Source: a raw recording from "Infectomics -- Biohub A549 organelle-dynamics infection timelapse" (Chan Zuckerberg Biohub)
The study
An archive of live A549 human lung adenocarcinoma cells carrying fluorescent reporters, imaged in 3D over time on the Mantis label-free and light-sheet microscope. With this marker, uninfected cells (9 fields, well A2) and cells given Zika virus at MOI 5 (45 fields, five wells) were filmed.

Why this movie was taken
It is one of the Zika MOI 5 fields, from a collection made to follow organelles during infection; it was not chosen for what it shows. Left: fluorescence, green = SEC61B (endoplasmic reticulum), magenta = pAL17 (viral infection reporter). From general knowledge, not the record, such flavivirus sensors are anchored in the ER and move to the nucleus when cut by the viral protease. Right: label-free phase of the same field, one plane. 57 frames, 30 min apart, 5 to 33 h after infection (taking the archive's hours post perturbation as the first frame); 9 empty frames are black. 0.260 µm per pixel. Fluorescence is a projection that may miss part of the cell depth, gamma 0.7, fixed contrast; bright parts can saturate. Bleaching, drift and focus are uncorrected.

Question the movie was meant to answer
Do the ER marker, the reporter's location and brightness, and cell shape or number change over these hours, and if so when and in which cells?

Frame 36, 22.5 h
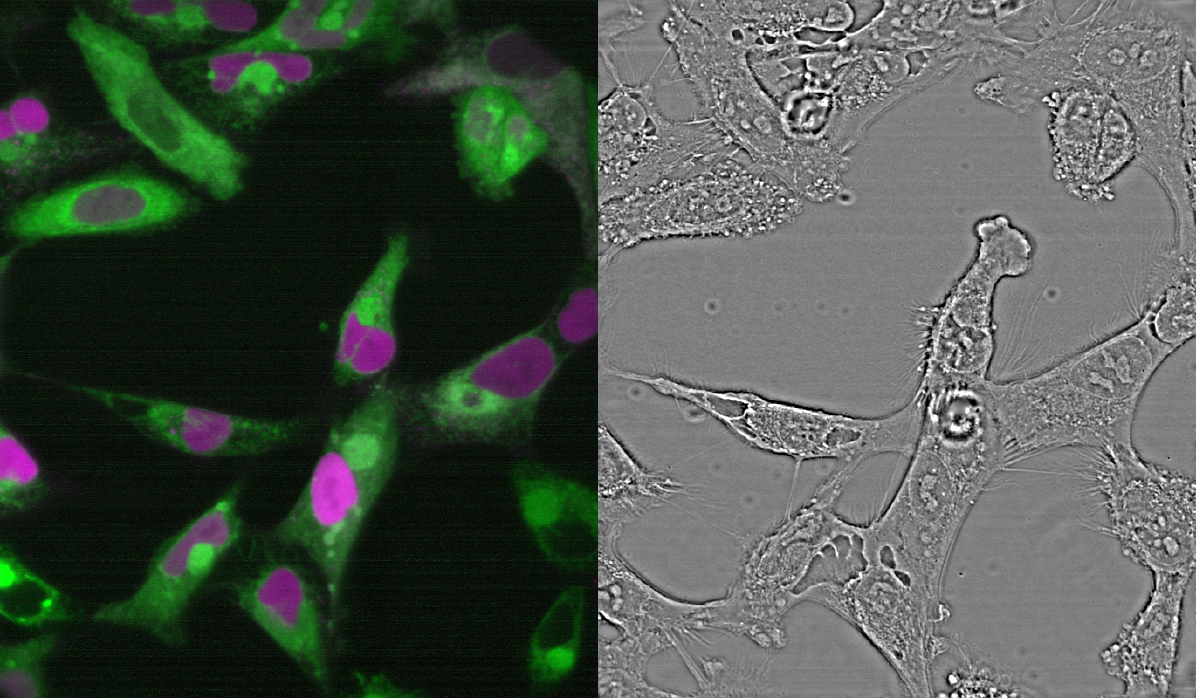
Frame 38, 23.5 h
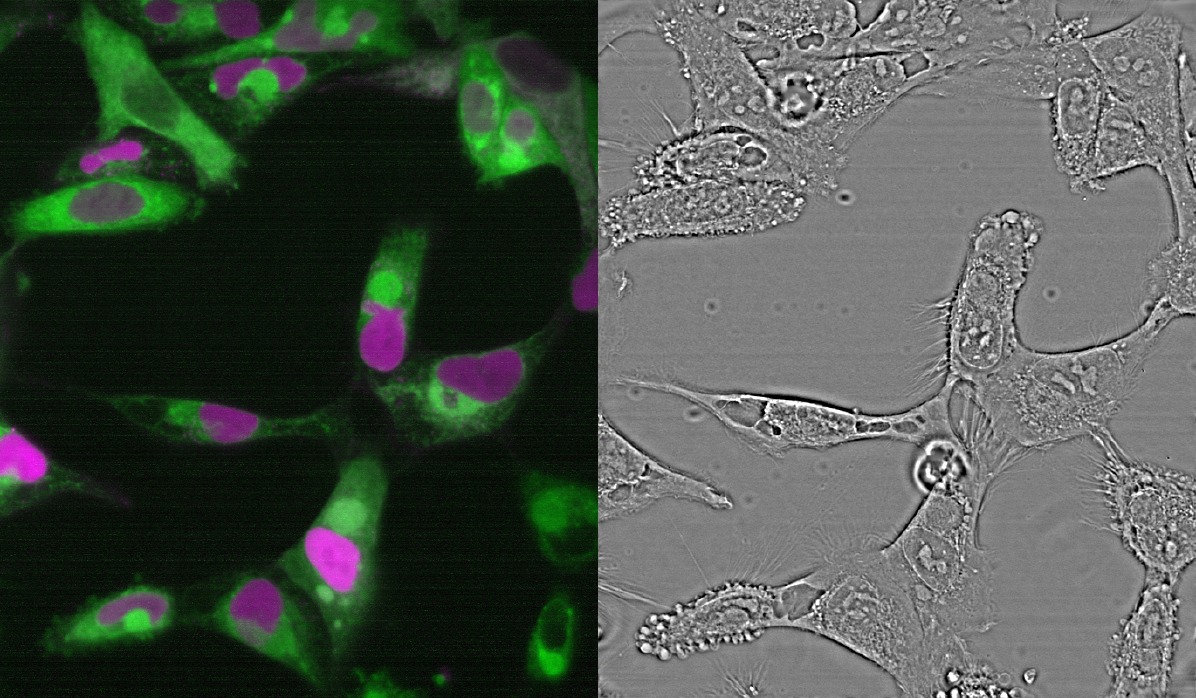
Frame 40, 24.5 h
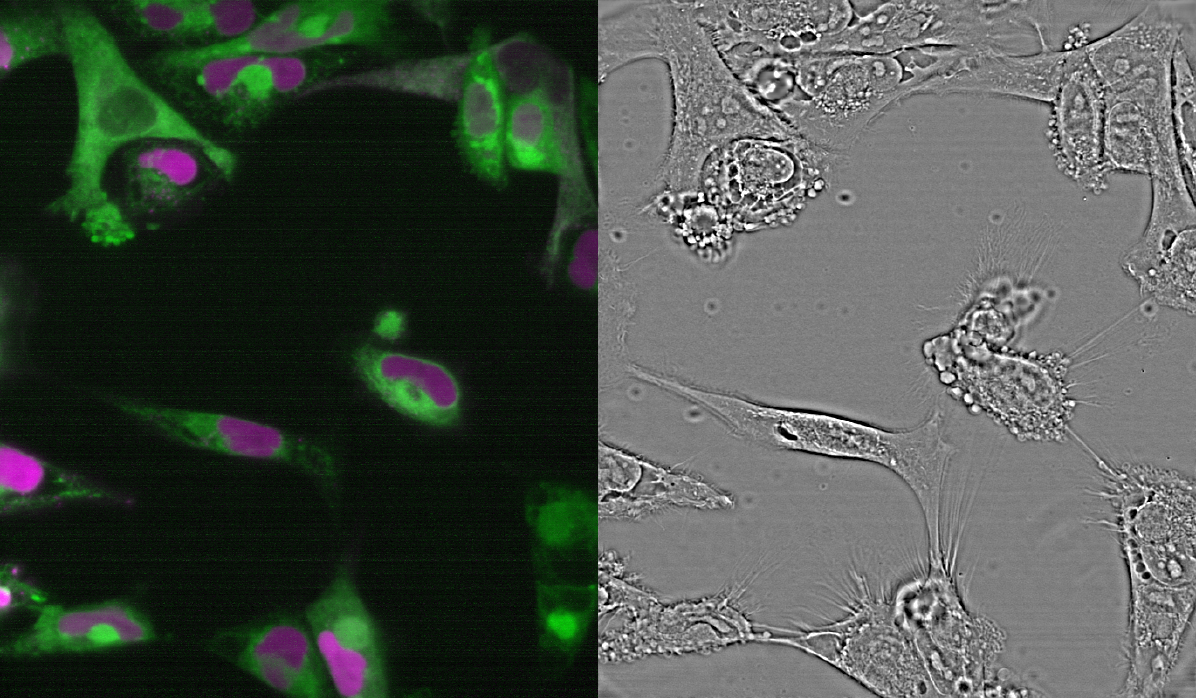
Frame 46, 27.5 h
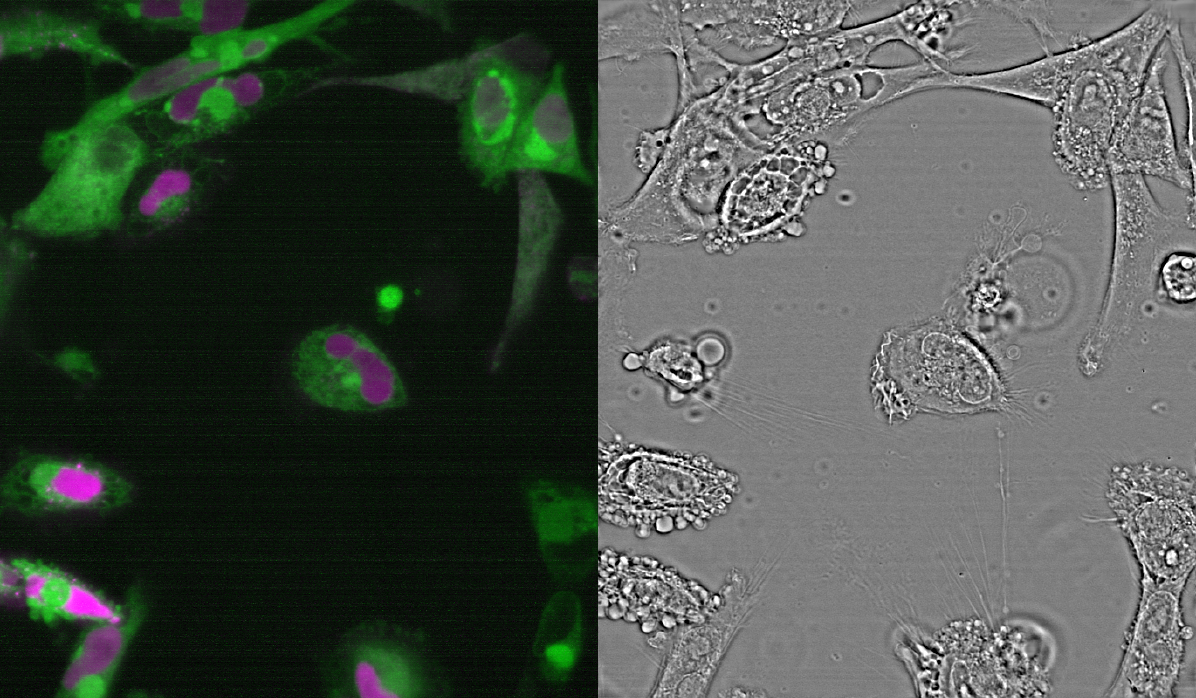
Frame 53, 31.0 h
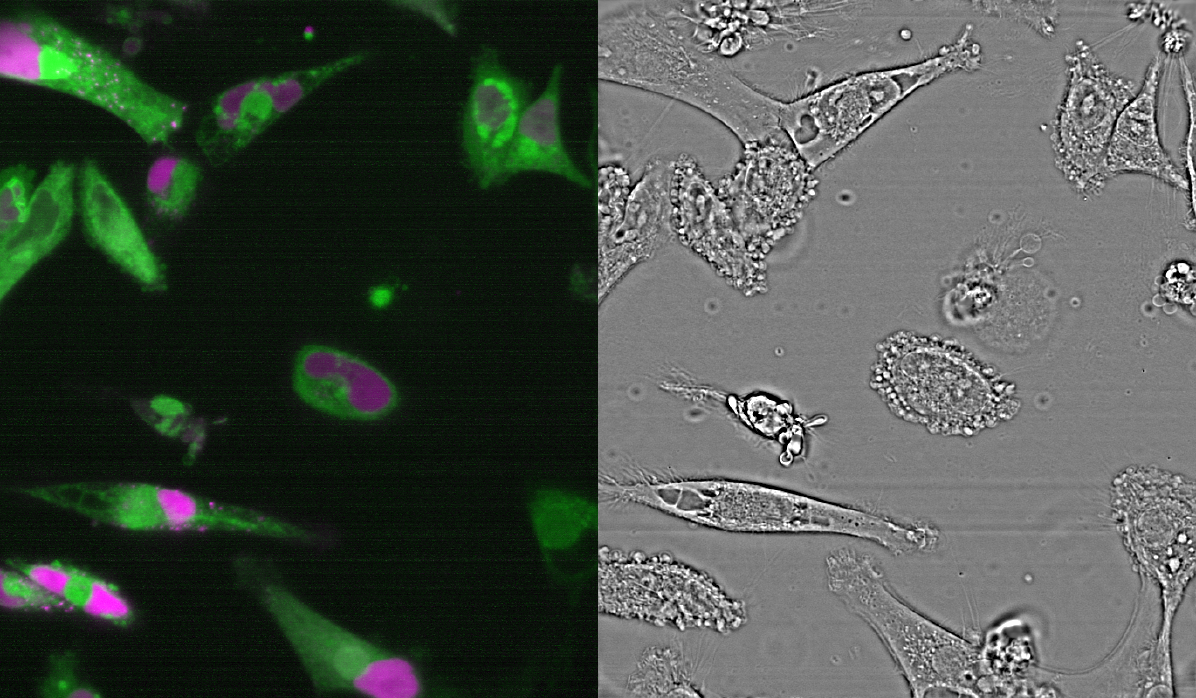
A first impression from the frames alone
Vacuolation after a neighbour's death may be corpse uptake rather than viral paraptosis. Seen: the pAL17-positive cell pushes between even-ER cells at 23.0-24.0 h. The SEC61B-bright cell touching it collapses by 24.5 h, and SEC61B-bright fragments lie against the survivor at 24.5-25.5 h. Those fragments are largely gone by 26.5 h while the survivor fills with large vacuoles, which are gone by about 30 h with its nucleus intact. Known: epithelial cells can engulf apoptotic neighbours. Inference: some vacuoles may be phagosomes being filled and digested. This would explain why the vacuolation reversed, which the notes attribute to osmotic or ER stress. The order of events also allows that the intruding infected cell harmed its neighbour through contact, competition or attempted cell-in-cell entry. One case, and coincidence is possible.

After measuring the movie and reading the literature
Some vacuoles came before the neighbour died
An infected cell that filled with clear vacuoles beside a dying neighbour already had one or two of them before that neighbour died, and similar vacuoles come and go in a few other infected cells, so swallowing the corpse is not well supported, although most vacuoles appeared after the death and what causes them was not tested.

What cannot be decided comes first. Corpse uptake needs cargo inside the vacuoles and more vacuolation with than without a corpse. The z-stack and markers are not available, and I obtained no rate. This is one event in one cell.

Between 23 and 24 h a cell with a pAL17-bright nucleus pushed between two SEC61B-bright cells. The lower one was intact at 24.0 h and a blebbing corpse by 24.5 h. The intruder was packed with roughly 15 vacuoles at 26.5-28 h, had almost none by 29-29.5 h, and survived to 33 h.

Vacuolation began before the death: one or two vacuoles are visible in 3 of 3 frames at 23.0-24.0 h, although the one at 24.0 h could be a gap between cells. Most of the increase came after the death, so the corpse or the squeezing may have enlarged a process already under way. In 16 of 16 hand-placed outlines SEC61B was dimmer inside (4-16) than in the ring (9-30), before and after; the comparison, mean against 75th percentile, leans that way. Phase numbers were less clear: 12 of 16 interiors were darker than background and 6 of 16 rings were no brighter than the interior.

Large bright corpse fragments numbered 3, 2 and 6 at 24.5-25.5 h and none in 4 of 4 frames at 26.5-28 h. A looser pixel count over a wider area did not vanish, and two fragments touched the intruder's edge. Its SEC61B sum fell to 28 h but rose at 29.5 h, unexplained. In phase, rounded remains at 26.5-27.5 h lay over or inside the other neighbour, which later divided. The 26.0 h frame is empty. The partial-depth projection and single phase plane could have made the fragments seem to disappear, and could hide dim cargo; they are unlikely to have made the vacuoles, seen in both channels.

Similar vacuoles were seen in 3 of 3 other infected movies and in none of the sampled frames of two overlapping control movies. One A4 cell gained them without a visible touching corpse and lost most, though a dead-looking cell lay near. A B3 group had them before corpses touched it, and lost them after contact.

Harm by the intruder rests on timing alone; one of two touched neighbours survived and divided, and the other looked granular hours earlier.

The nearest paper opened reports vacuoles in 217 of 247 Zika-infected neural progenitors. The original paraptosis paper was not available. Only regression with survival, at three sites, might be new. Cause and membrane origin are untested.

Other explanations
1. Intruder's vacuoles mainly phagosomes: about 8%; uptake of some small pieces: about 20%. For: most vacuoles follow contact, fragments touch its edge at f40-41, SEC61B sum rises at f50, quenching could hide cargo, f43 is empty. Against: 1-2 vacuoles precede the death, lumens empty in 16 of 16 ROIs, 0 bright fragments in 4 of 4 later frames, remains lie on the other neighbour.
2. The death or contact enlarged a vacuolation already under way (signals, squeezing, osmotic): about 30%, compatible with the best explanation. For: the timing of the increase and flattening at f38-39. Untested.
3. The other bright neighbour covered or took up the corpse: about 35%. For: phase bodies in its outline at f44-46. Against: out of focus; no bright cargo or clear hole in its SEC61B.
4. Corpse rose out of the imaged depth or floated away: about 50%. Against: bodies still visible in phase.
5. Intruder harmed its neighbour by contact or cell-in-cell entry: about 10%. For: timing. Against: 1 of 2 touched neighbours survived and divided; the victim looked granular from about f30 and had nuclear reporter signal.
6. Imaging artefact as cause of the vacuoles: under 5%. They appear in both channels. Projection and focus could, however, explain the fragments' disappearance.

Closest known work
Nearest opened: PMC9555206 (passages). Zika-infected human neural progenitors form cytoplasmic vacuoles, 217 of 247 infected cells, called a sign of paraptosis. Same: vacuolation with Zika. Different: electron microscopy, other cells, and no mention of reversal or corpses in the passages read. It cites Monel et al. 2017 (PMC5470047), ER-derived vacuolization and paraptosis-like death in HeLa, fibroblasts and astrocytes; not in the open collection, so known only through that citing text.
PMC7697661 and PMC7508361 (search openings only): vacuoles in Zika-infected neural progenitors; caspase-independent death in myoblasts.
PMC6695441 (opened by keyword, a check, only Methods passages returned; abstract): 21 normal tissue cell lines phagocytose. Makes uptake plausible, not shown here.
PMC10837083, PMC5712531, PMC7448217 (abstracts only): non-professional cells take up infected or apoptotic cells.
Left as possibly new: only the regression of vacuoles with survival, at 3 sites, and the main Zika vacuole paper could not be checked for it. Six searches linked no Zika vacuoles to corpse uptake.

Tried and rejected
Automatic vacuole area: rejected, marks granules and misses large vacuoles; its values, 15-96 um2 in f37-39 and 27-104 um2 in f40-50, show no clean step at the death and are not used either way. Field-wide detector: FAILED its positive control, marking about 1 of roughly 15 visible vacuoles in the intruder at f45. Its counts from f31 on (infected 1-12 per frame, uninfected 0-3, overlapping) are not evidence. Two A2 controls proved to overlap. Rate of vacuolation by corpse contact: not obtained. One call remained at revision, so no new test could be run.

